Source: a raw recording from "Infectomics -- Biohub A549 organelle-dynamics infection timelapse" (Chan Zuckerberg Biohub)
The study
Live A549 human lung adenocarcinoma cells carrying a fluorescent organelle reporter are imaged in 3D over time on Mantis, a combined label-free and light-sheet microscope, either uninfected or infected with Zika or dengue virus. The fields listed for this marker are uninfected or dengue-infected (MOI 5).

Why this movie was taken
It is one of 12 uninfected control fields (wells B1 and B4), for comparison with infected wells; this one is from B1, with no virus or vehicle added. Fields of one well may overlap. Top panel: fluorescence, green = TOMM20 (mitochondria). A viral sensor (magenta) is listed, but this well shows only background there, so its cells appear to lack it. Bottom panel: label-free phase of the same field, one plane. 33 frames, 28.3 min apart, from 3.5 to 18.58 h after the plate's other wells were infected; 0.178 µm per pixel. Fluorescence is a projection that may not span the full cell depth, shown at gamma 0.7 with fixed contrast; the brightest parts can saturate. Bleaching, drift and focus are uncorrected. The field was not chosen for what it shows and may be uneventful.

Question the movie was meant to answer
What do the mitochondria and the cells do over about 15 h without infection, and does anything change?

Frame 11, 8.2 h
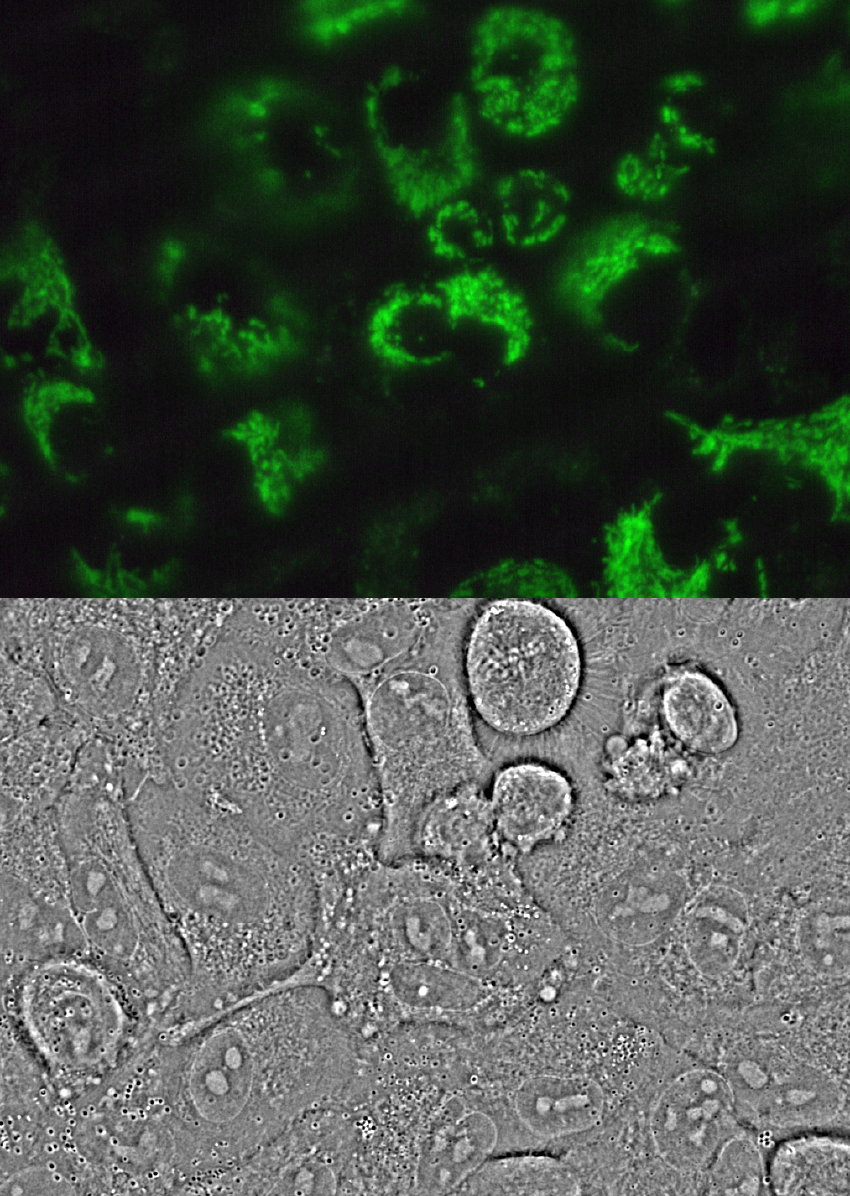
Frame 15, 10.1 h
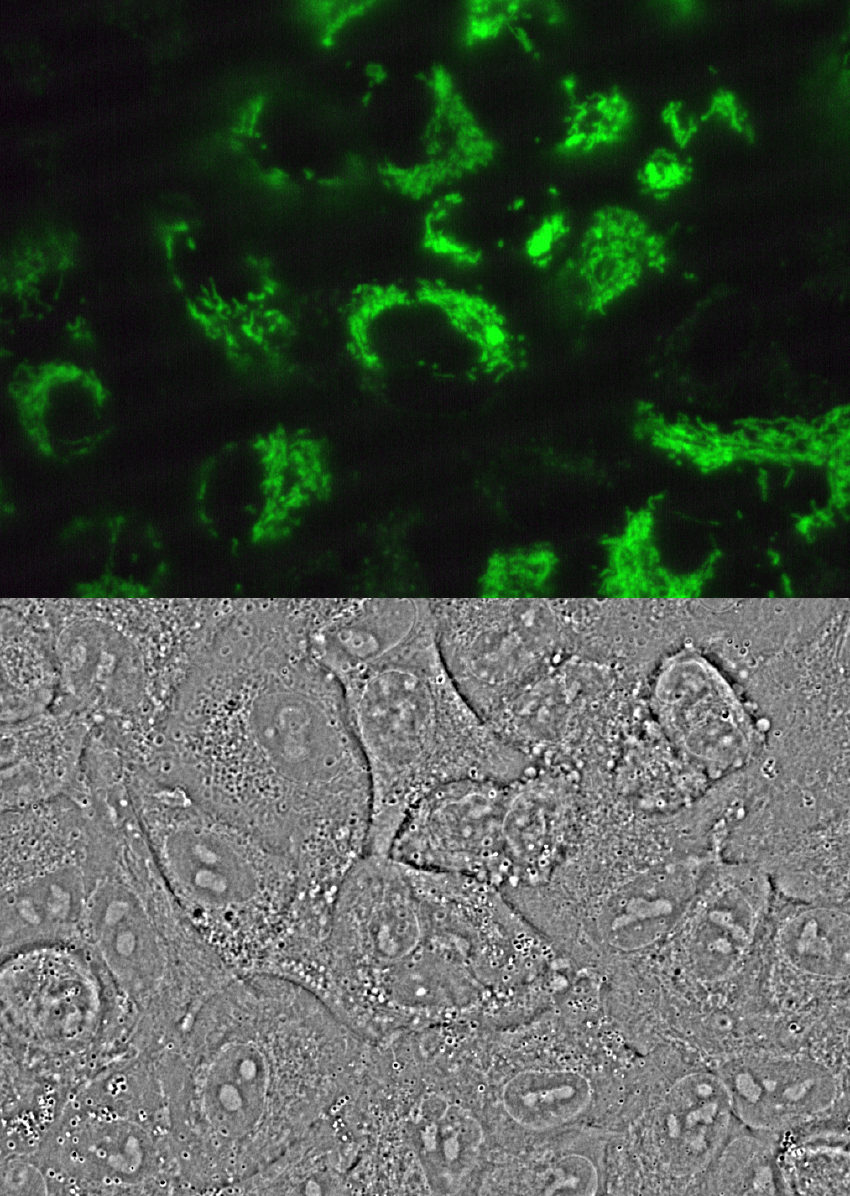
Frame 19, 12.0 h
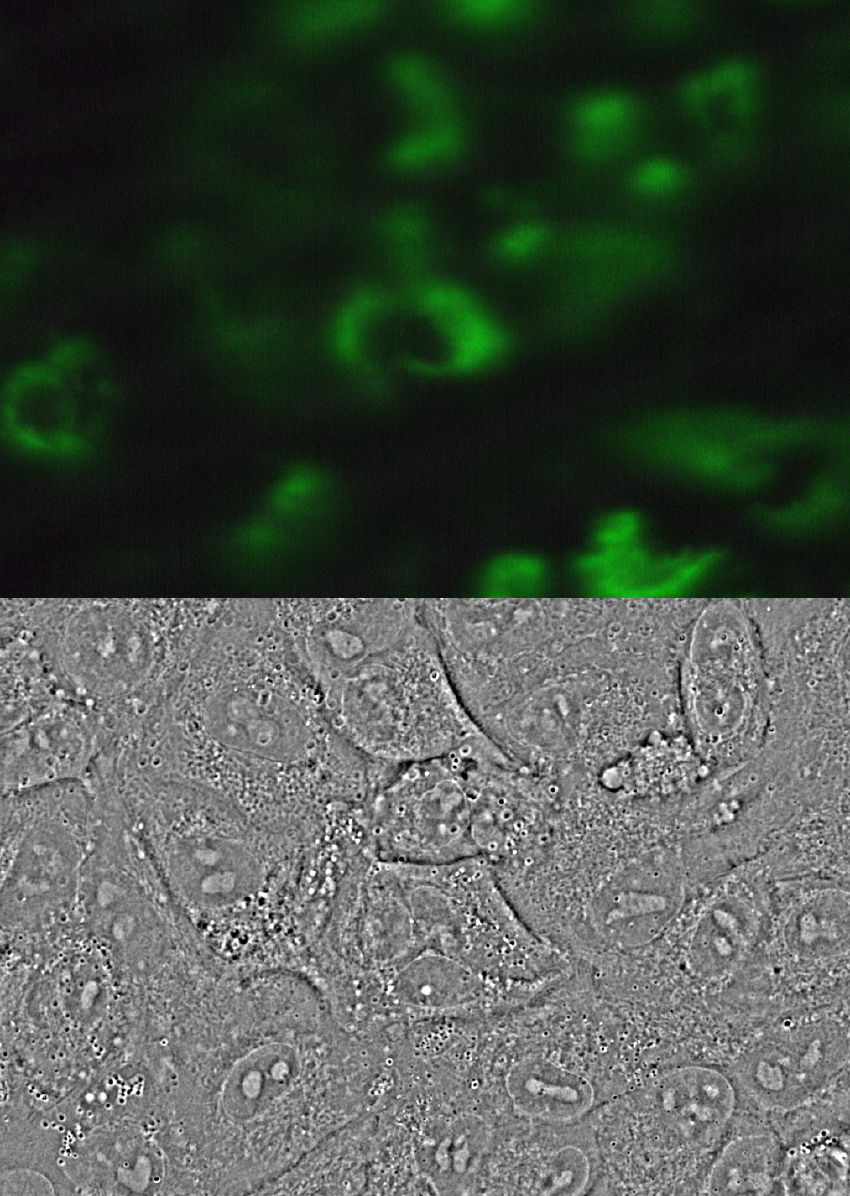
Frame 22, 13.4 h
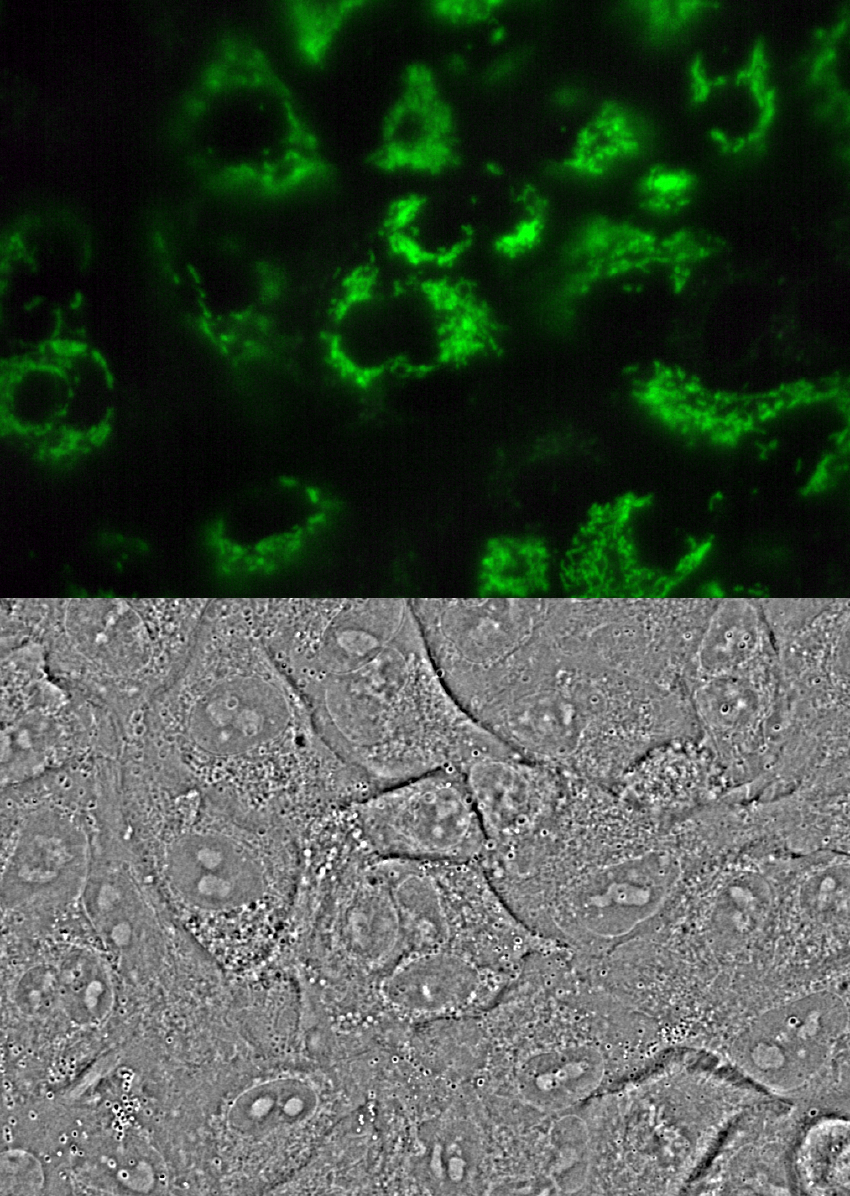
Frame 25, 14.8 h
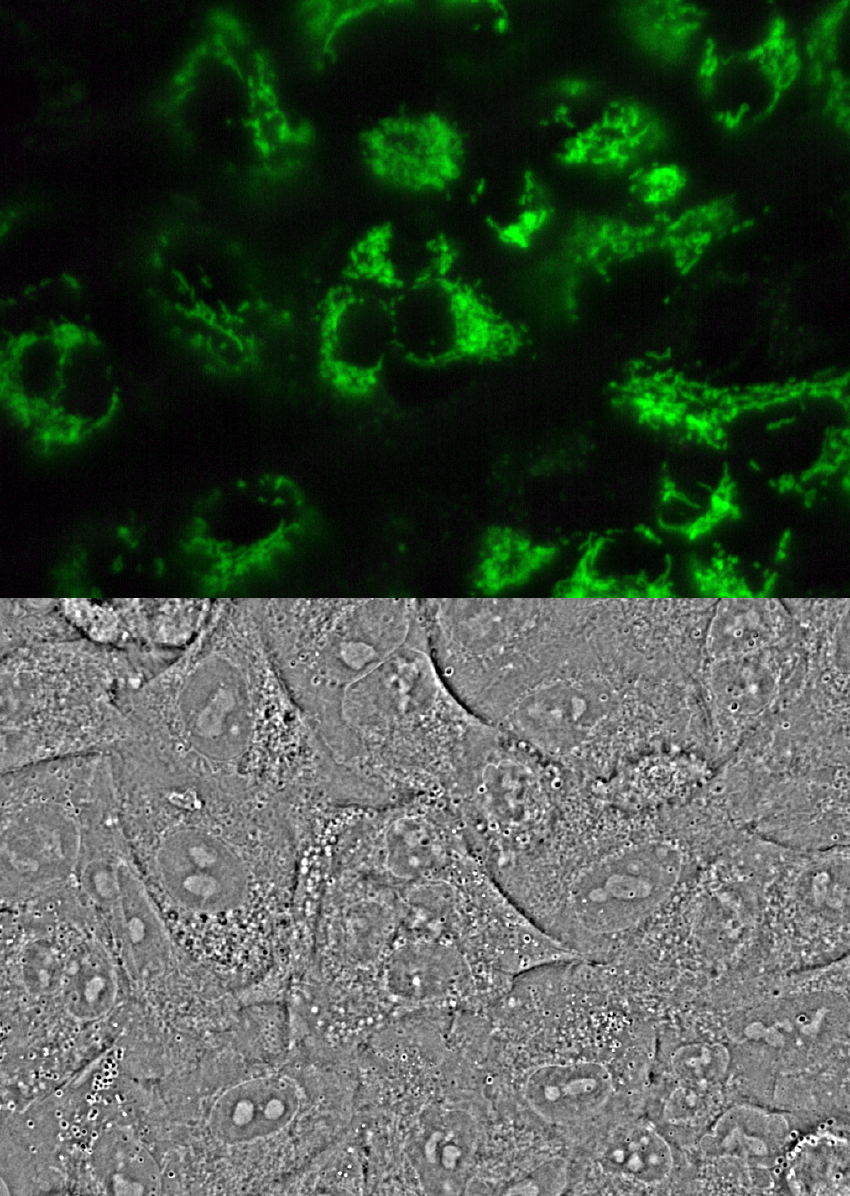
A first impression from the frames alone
A division gives a binucleate cell and a small, apparently nucleus-free body that keeps mitochondria for about 10 h and later spreads. Seen: a cell rounded at frame 9 is two touching bodies at frame 11, both with TOMM20. From frame 14 the larger body holds two nuclear outlines with mitochondria between them. The small body blebs, stays granular with a compact TOMM20 patch, shows no nucleus, then lowers and elongates from about frame 27 and is still present at the end. Known: failed or displaced furrowing can make binucleate cells, and cytoplasts without nuclei can adhere and move for hours. Inference: the furrow cut off cytoplasm and mitochondria without chromosomes, giving a natural cytoplast. Its mitochondria stay resolvable rather than dispersing, so rapid death is unlikely. A nucleus hidden by blebs or outside the single phase plane remains possible.

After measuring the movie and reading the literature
One division: two-nucleus cell plus likely nucleus-free sister
In one division in an untreated culture, both new nuclei appear to have ended up in one half of a cancer cell, while the other half, with mitochondria but no visible nucleus, stayed intact for the remaining 10 hours of the film; no DNA stain was available to prove it lacked a nucleus.

What could not be tested comes first: there is no DNA marker, only one phase plane, and no frame of the furrow. That the small body lacks chromatin, was fully cut off, or arose from a displaced furrow is inference from one event.

A mononucleate A549 cell in an uninfected well rounds up at 7.3-7.7 h and by 8.2 h is two touching bodies, both containing TOMM20-labelled mitochondria. Normally each would hold a nucleus, as in the two neighbouring divisions. Here the larger, smooth body re-forms two nuclei within one outline, with mitochondria round and between them. Their areas, 89-105 µm², match or slightly exceed those of the sisters of one neighbouring division, 85-93 µm². By size, both look like complete daughter nuclei.

The other body blebs and stays granular. It covers about 130-155 µm² and would be almost filled by a normal nucleus, yet in 6 of 6 measured frames its largest TOMM20-free circle is only 3.4-5.0 µm across. Discs placed on real nuclei are nearly empty of TOMM20 (0.00-0.10); the emptiest disc in the body is 0.14-0.54. The margin is thin in frame 22, one nucleus reached 0.18 over its wider ellipse, and a small hollow is visible in frames 11 and 15, which were not measured. Phase texture does not discriminate, so the missing rim and nucleoli rest on the eye. The projection could let mitochondria above or below a nucleus fill its void. One blebbing cell in another well still shows its nucleus, so blebs do not necessarily hide one.

The body does not visibly die. Its TOMM20 signal stays at 907-1070 in 14 of 18 frames measured, with unexplained lower values in frames 11, 16, 17 and 26, and mitochondria remain resolvable to the end. Late on the patch becomes longer and narrower without gaining area: it elongates rather than spreads. Healthy respiration is not shown.

The best explanation is displaced cytokinesis giving a binucleate cell and a natural cytoplast, about 0.7. A small or hidden nucleus, or a lobe still attached to its sister, remains possible.

No repeat was noticed in 5 other movies screened at alternate frames. The record has no paper. The nearest paper opened, PMC3382600, reports asymmetric and multi-daughter divisions under confinement; binucleation and enucleated-cell movement are known separately. What is left is a single, clean example followed for 10 h, testable with the archive's own 3D phase volume and predicted nucleus channel.

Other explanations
1) The small body holds a hidden, small or condensed nucleus or micronuclei. For: one phase plane, limited-depth projection, granularity, small hollow in frames 11 and 15. Against: two full-size nuclei already in the sister; TOMM20 fills its centre later. About 0.15.
2) Furrow regression made a binucleate cell and the body is a lobe or bleb still attached. For: contact until about frame 25, a thin edge joining its tip. Against: separate outlines from frame 12, different texture, independent shape later. About 0.10.
3) One of the two nuclei belongs to an overlapping neighbour. Against: one common outline in frames 14-18, mitochondria between and round both, neighbour's daughters seen elsewhere. About 0.03.
4) Dying daughter or apoptotic fragment. Against: TOMM20 steady in most frames and mitochondria resolvable for about 10 h; TOMM20 does not report potential, so health is not shown. About 0.02 for rapid death.
Display or projection: the fluorescence projection may miss depth, so mitochondria lying above or below a nucleus could fill its void; this could mimic the TOMM20 result. It could not make the two nuclei, which are seen in the single-plane phase.

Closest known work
Nearest opened: PMC3382600 (keyword passages): confined mitosis gives asymmetric and multi-daughter divisions with fusion of daughters. Same: unequal division and fused daughters; differs: imposed confinement, and no anucleate daughter in the passages returned.
PMC8065111 (keyword passages): cytokinesis requires polar actin depletion; its reference list includes Sedzinski 2011 (Nature) on polar contractility destabilising furrow position. Same: a possible mechanism; differs: no anucleate daughter in the passages. I recall that displaced furrows can leave both nuclei on one side, but Sedzinski 2011 was not opened (lead, not a test).
PMC4910772, PMC5438690, PMC3282064, keyword searches only: binucleation by failed cytokinesis; no anucleate sister found.
PMC7500557, PMC12341899 (abstracts only): experimentally enucleated cells studied mechanically and moving; here the body arises from division.
PMC6702736 (abstract only): cytofission and binucleation after detachment.
Left as new: only the follow-up, for about 10 h, of mitochondria in a spontaneous, probably anucleate daughter, n = 1.

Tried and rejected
Phase-texture SD as a nucleus detector: fails to separate known nuclei from the body. Total 'spreading': TOMM20 area does not grow. Possible second case in B4 (other4, frames 22-33): the blebbing granular cell has a visible nucleus, so it is not a repeat. Extra nucleus from the adjacent division: rejected by following its daughters. Exact division counts were not made, and the void test was not run on frames 11-17 or on whole nuclei.

